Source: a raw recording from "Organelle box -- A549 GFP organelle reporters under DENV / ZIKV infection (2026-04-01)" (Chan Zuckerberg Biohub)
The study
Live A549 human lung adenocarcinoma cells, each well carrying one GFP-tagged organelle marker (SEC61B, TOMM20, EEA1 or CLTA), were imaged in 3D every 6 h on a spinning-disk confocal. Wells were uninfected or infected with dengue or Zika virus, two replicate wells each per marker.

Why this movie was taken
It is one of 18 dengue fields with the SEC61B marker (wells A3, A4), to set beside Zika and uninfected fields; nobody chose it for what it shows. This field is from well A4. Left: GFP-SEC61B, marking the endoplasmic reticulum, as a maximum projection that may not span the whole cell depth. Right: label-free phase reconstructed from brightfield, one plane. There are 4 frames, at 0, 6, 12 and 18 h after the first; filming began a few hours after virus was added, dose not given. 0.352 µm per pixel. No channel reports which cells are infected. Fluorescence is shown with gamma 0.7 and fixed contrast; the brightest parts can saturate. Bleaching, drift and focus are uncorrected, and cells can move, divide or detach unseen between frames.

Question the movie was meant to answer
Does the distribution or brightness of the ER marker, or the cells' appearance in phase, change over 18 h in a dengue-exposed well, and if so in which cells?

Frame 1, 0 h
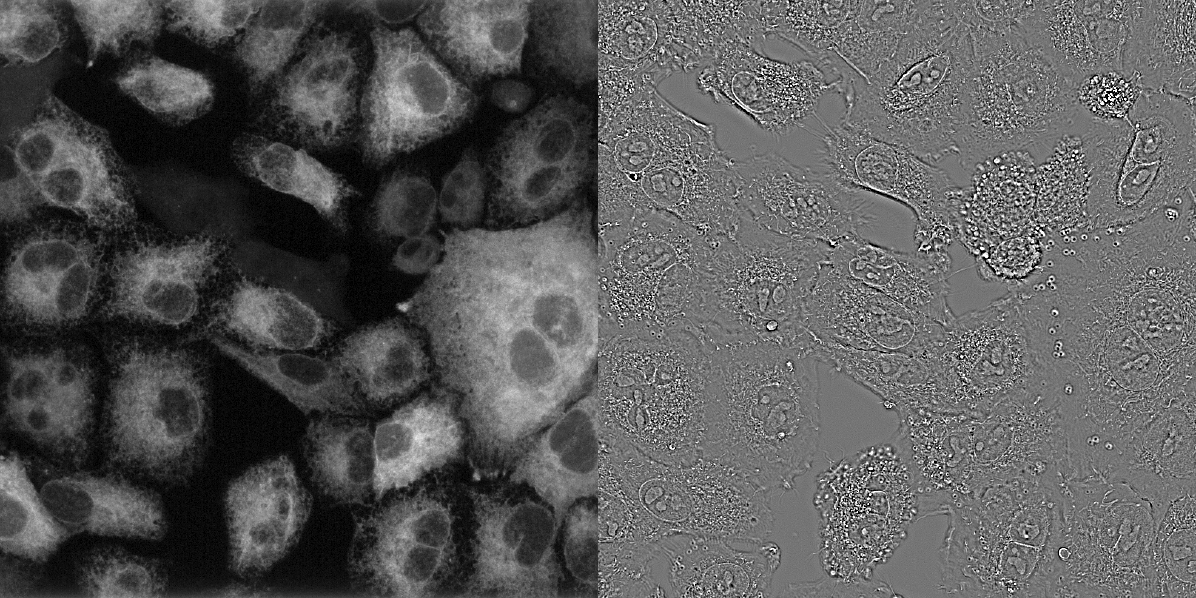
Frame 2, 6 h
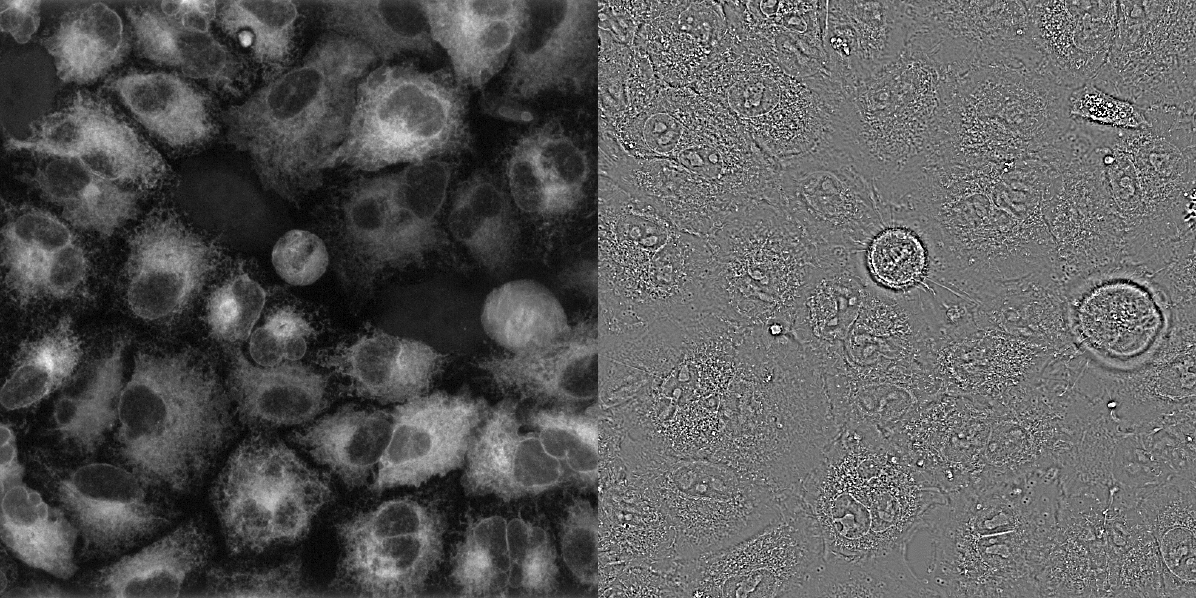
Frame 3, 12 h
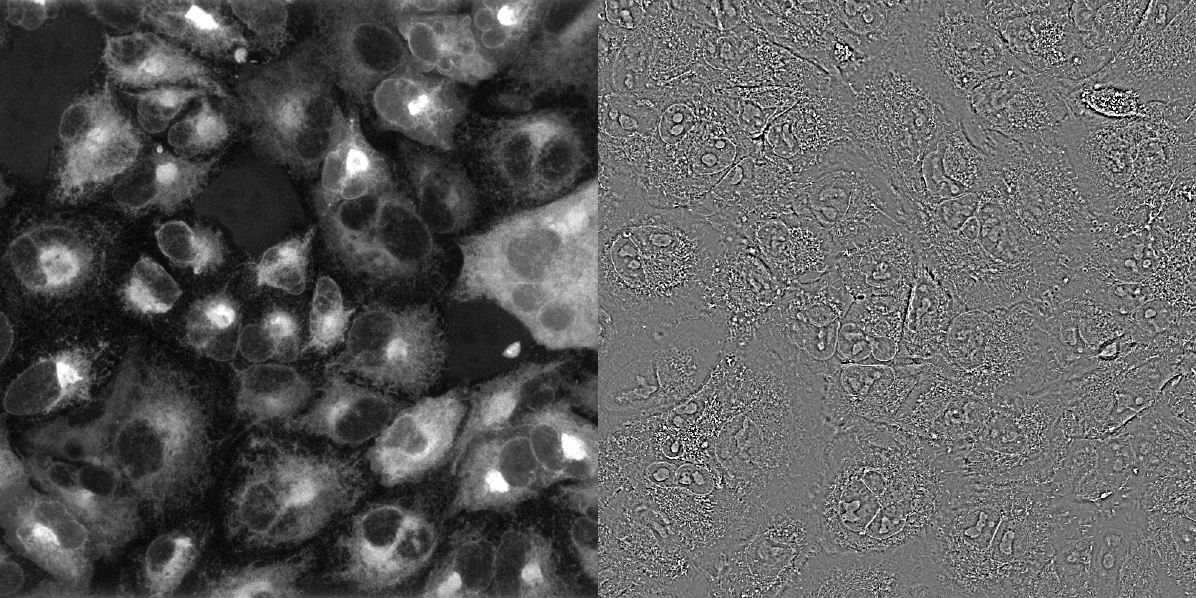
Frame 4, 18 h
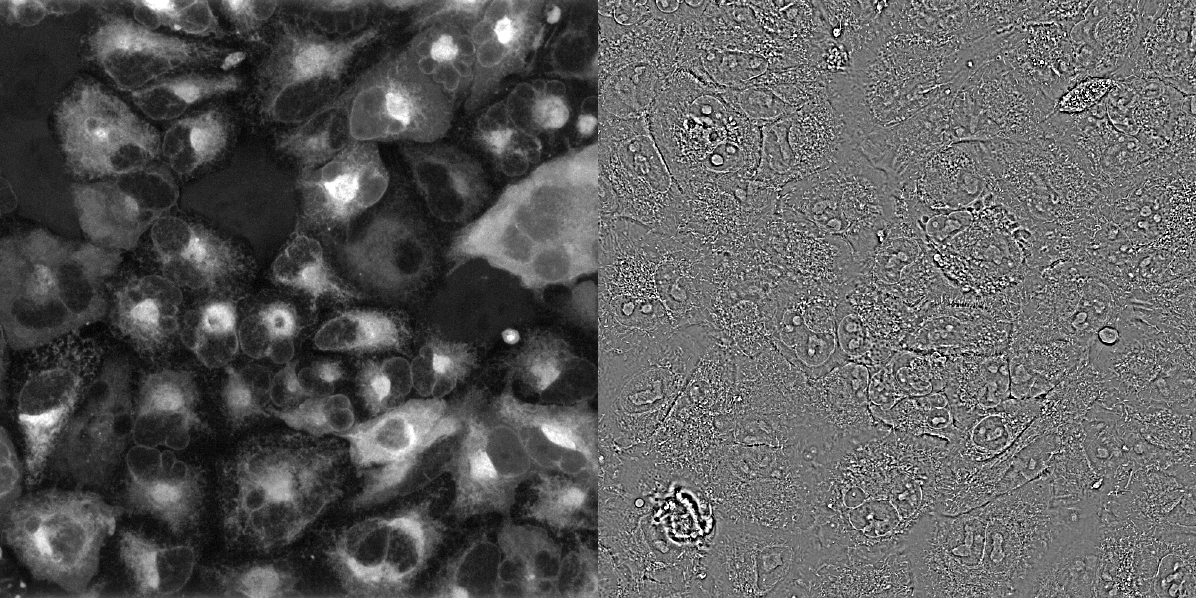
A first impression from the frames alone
ER marker gathers into compact juxtanuclear bodies in many cells within one 6 h window, then nearly plateaus. The frames show lacy or diffuse perinuclear ER at 0 h and two clear small bodies at 6 h. By 12 h compact, SEC61B-bright bodies sit in many well-separated cells, and by 18 h in most readable ones. The notes' area measure of concentrated ER rises mainly between 6 and 12 h (about 330 to 1,630 µm²) and little afterwards (1,890 µm²). Compared uninfected fields lack the bodies. Flaviviruses are known to rearrange ER membrane for replication. The step-like onset in scattered cells suggests one near-synchronous infection cycle or a shared stress response rather than spread from neighbour to neighbour; that is inference. The plateau could mean that responding cells or available membrane are used up, though saturation and the fixed threshold could exaggerate it.

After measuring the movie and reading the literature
Dengue-exposed cells gather ER into bright perinuclear bodies
In a dengue-exposed well of lung cells, 7 of 41 cells at 6 h and 36 of 47 at 18 h had their endoplasmic reticulum gathered into a bright body beside the nucleus, which looks like the virus replication compartments already described in print, although nothing here shows which cells are infected.

In this dengue-exposed field the ER of most A549 cells gathers beside the nucleus. What is not tested comes first: no channel marks infected cells, and there is no inactivated-virus well, so the cause is inferred.

At the start the ER is a lace around the nucleus. By eye, 7 of 41 cells carry a bright body at 6 h, 29 of 43 at 12 h and 36 of 47 at 18 h. An automatic count set against uninfected cells gives 0 of 29, 8 of 36, 22 of 33 and 32 of 43. Shuffled, label-hidden patches give 0, 2, 8 and 5 of 9, with 0 of 18 uninfected; the last drop is against a steady rise, but the sample is small. Body area goes 0, 182, 1059, 1317 µm².

The other dengue well repeats it (30 of 55 peaks at 18 h). Two uninfected fields do not (5 of 75), and two Zika fields show it in a few cells without a rise after 6 h (16 of 73). Focus is steady and saturation is 5-16% of body area. The maximum projection could exaggerate thick ER, but it does not make bodies in uninfected cells. It does not conserve signal, so whether ER moves or is also made is open.

The first reader's observation stands. The interpretation stands in part. 'Near-synchronous' is too strong: of seven cells followed with a clear rise, three had strong bodies by 6 h and four rose by 12 h. One more gained a cap at 18 h by eye, though its ratio did not rise. With 6 h frames a sigmoid looks like a step. Body-bearing cells are not clustered (p=0.25 to 0.67), a weak test. The plateau is a slowing, most simply because most cells have responded; area still grows 13-24% at relative thresholds.

This is known biology. PMC8699624 describes compact, often ring-shaped ER bodies beside a bean-shaped nucleus, in 23% of ZIKV-infected cells at 12 h and 79% at 24 h, with similar DENV-2 toroids. PMC10754076 filmed ER gathering into compartments that hold dsRNA and viral proteins, and states that DENV does likewise. PMC13288479 reports clustering in A549 with a similar rise for WNV. What is left as new is a tagged SEC61B view in living dengue-exposed A549.

One lead remains: dengue wells respond more than Zika wells (62 of 98 against 16 of 73 peaks), opposite to the published order. Unknown dose, strain and infected fraction could account for it. Staining for dsRNA or NS3 would settle which cells are infected. No paper accompanies the record.

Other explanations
1. ER or proteotoxic stress with aggresome-like gathering at the centrosome. In WNV and ZIKV infected A549 this accompanies replication complexes, so it may be part of the same process. As a cause independent of replication (for example something in the inoculum) it is untested: there is no mock-inoculum or inactivated-virus well. About 0.08.
2. Secreted factor or interferon. For: no neighbour clustering. Against: A, B and C precede others by a frame, and 11 of 47 cells lack a body at 18 h. About 0.04.
3. Crowding, rounding or mitosis. Uninfected field un2_0 reaches similar foreground cover (0.81 against 0.83) with 4 of 45 peaks above the cut. About 0.01.
4. Focus, saturation or projection. Sharpness steady, saturation a minority. The maximum projection could exaggerate contrast where ER is thick in z, but the same projection in uninfected fields gives no bodies. About 0.02.
5. Neighbour-to-neighbour spread as an added contribution cannot be excluded with 6 h frames.
Plateau: most cells already respond; membrane exhaustion is untested.

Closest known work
Nearest: PMC8699624 (opened passages): ZIKV condenses ER into a compact juxtanuclear, mostly toroidal viroplasm with a concave nucleus, 23% of infected cells at 12 h and 79% at 24 h; DENV-2 forms similar toroids (calnexin), mature at 48 h. Differs: fixed astrocytoma cells, stained virus.
PMC10754076 (opened passages): live ER reporter gathers into perinuclear main replication compartments of 50-300 µm² with dsRNA and NS proteins, steep rise from 16 h; text says DENV does the same (Figure S2B-E, not seen). Differs: mainly ZIKV, HeLa named for the live series.
PMC13288479 (opened passages): WNV and ZIKV in A549, asymmetric replication complexes and modified ER at the centrosome, about 16%, 65%, 80% at 16, 24, 40 h (WNV). Same cell line; not dengue.
PMC9640912 (opened passages): live DENV, perinuclear ER intensity rises with infection per cell. Differs: transfected reporter, U2OS in the methods passages read.
PMC13517270 (opened passages): ZIKV NS3 alone forms a similar ER-recruiting compartment; only one ZIKV strain gave consistent toroids.
PMC7708840 and PMC11915877 (abstracts only): dense central ER in ZIKV; JEV NS1 concentrates perinuclear ER.
Left as new: only the combination of tagged SEC61B, live A549 and dengue at 6 h steps.

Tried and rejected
Saturation and fixed-threshold explanations, focus and brightening, crowding. Neighbour clustering by permutation, none found, weak power. Fixed threshold 0.45 is a poor body measure: already 1688 µm² at 0 h in lacy or diffuse bright cells. Peak/median failed to register the 18 h cap in bright cell I, and blinded eye-scoring accepted four patches below the automatic cut (2.88 to 3.12), so the automatic count misses weak bodies. Phase: no distinct counterpart in the one crop examined. Nuclear lobing was seen but not measured, and occurs in some uninfected cells. An earlier draft said ER is 'mostly moved'; a maximum projection cannot settle that.

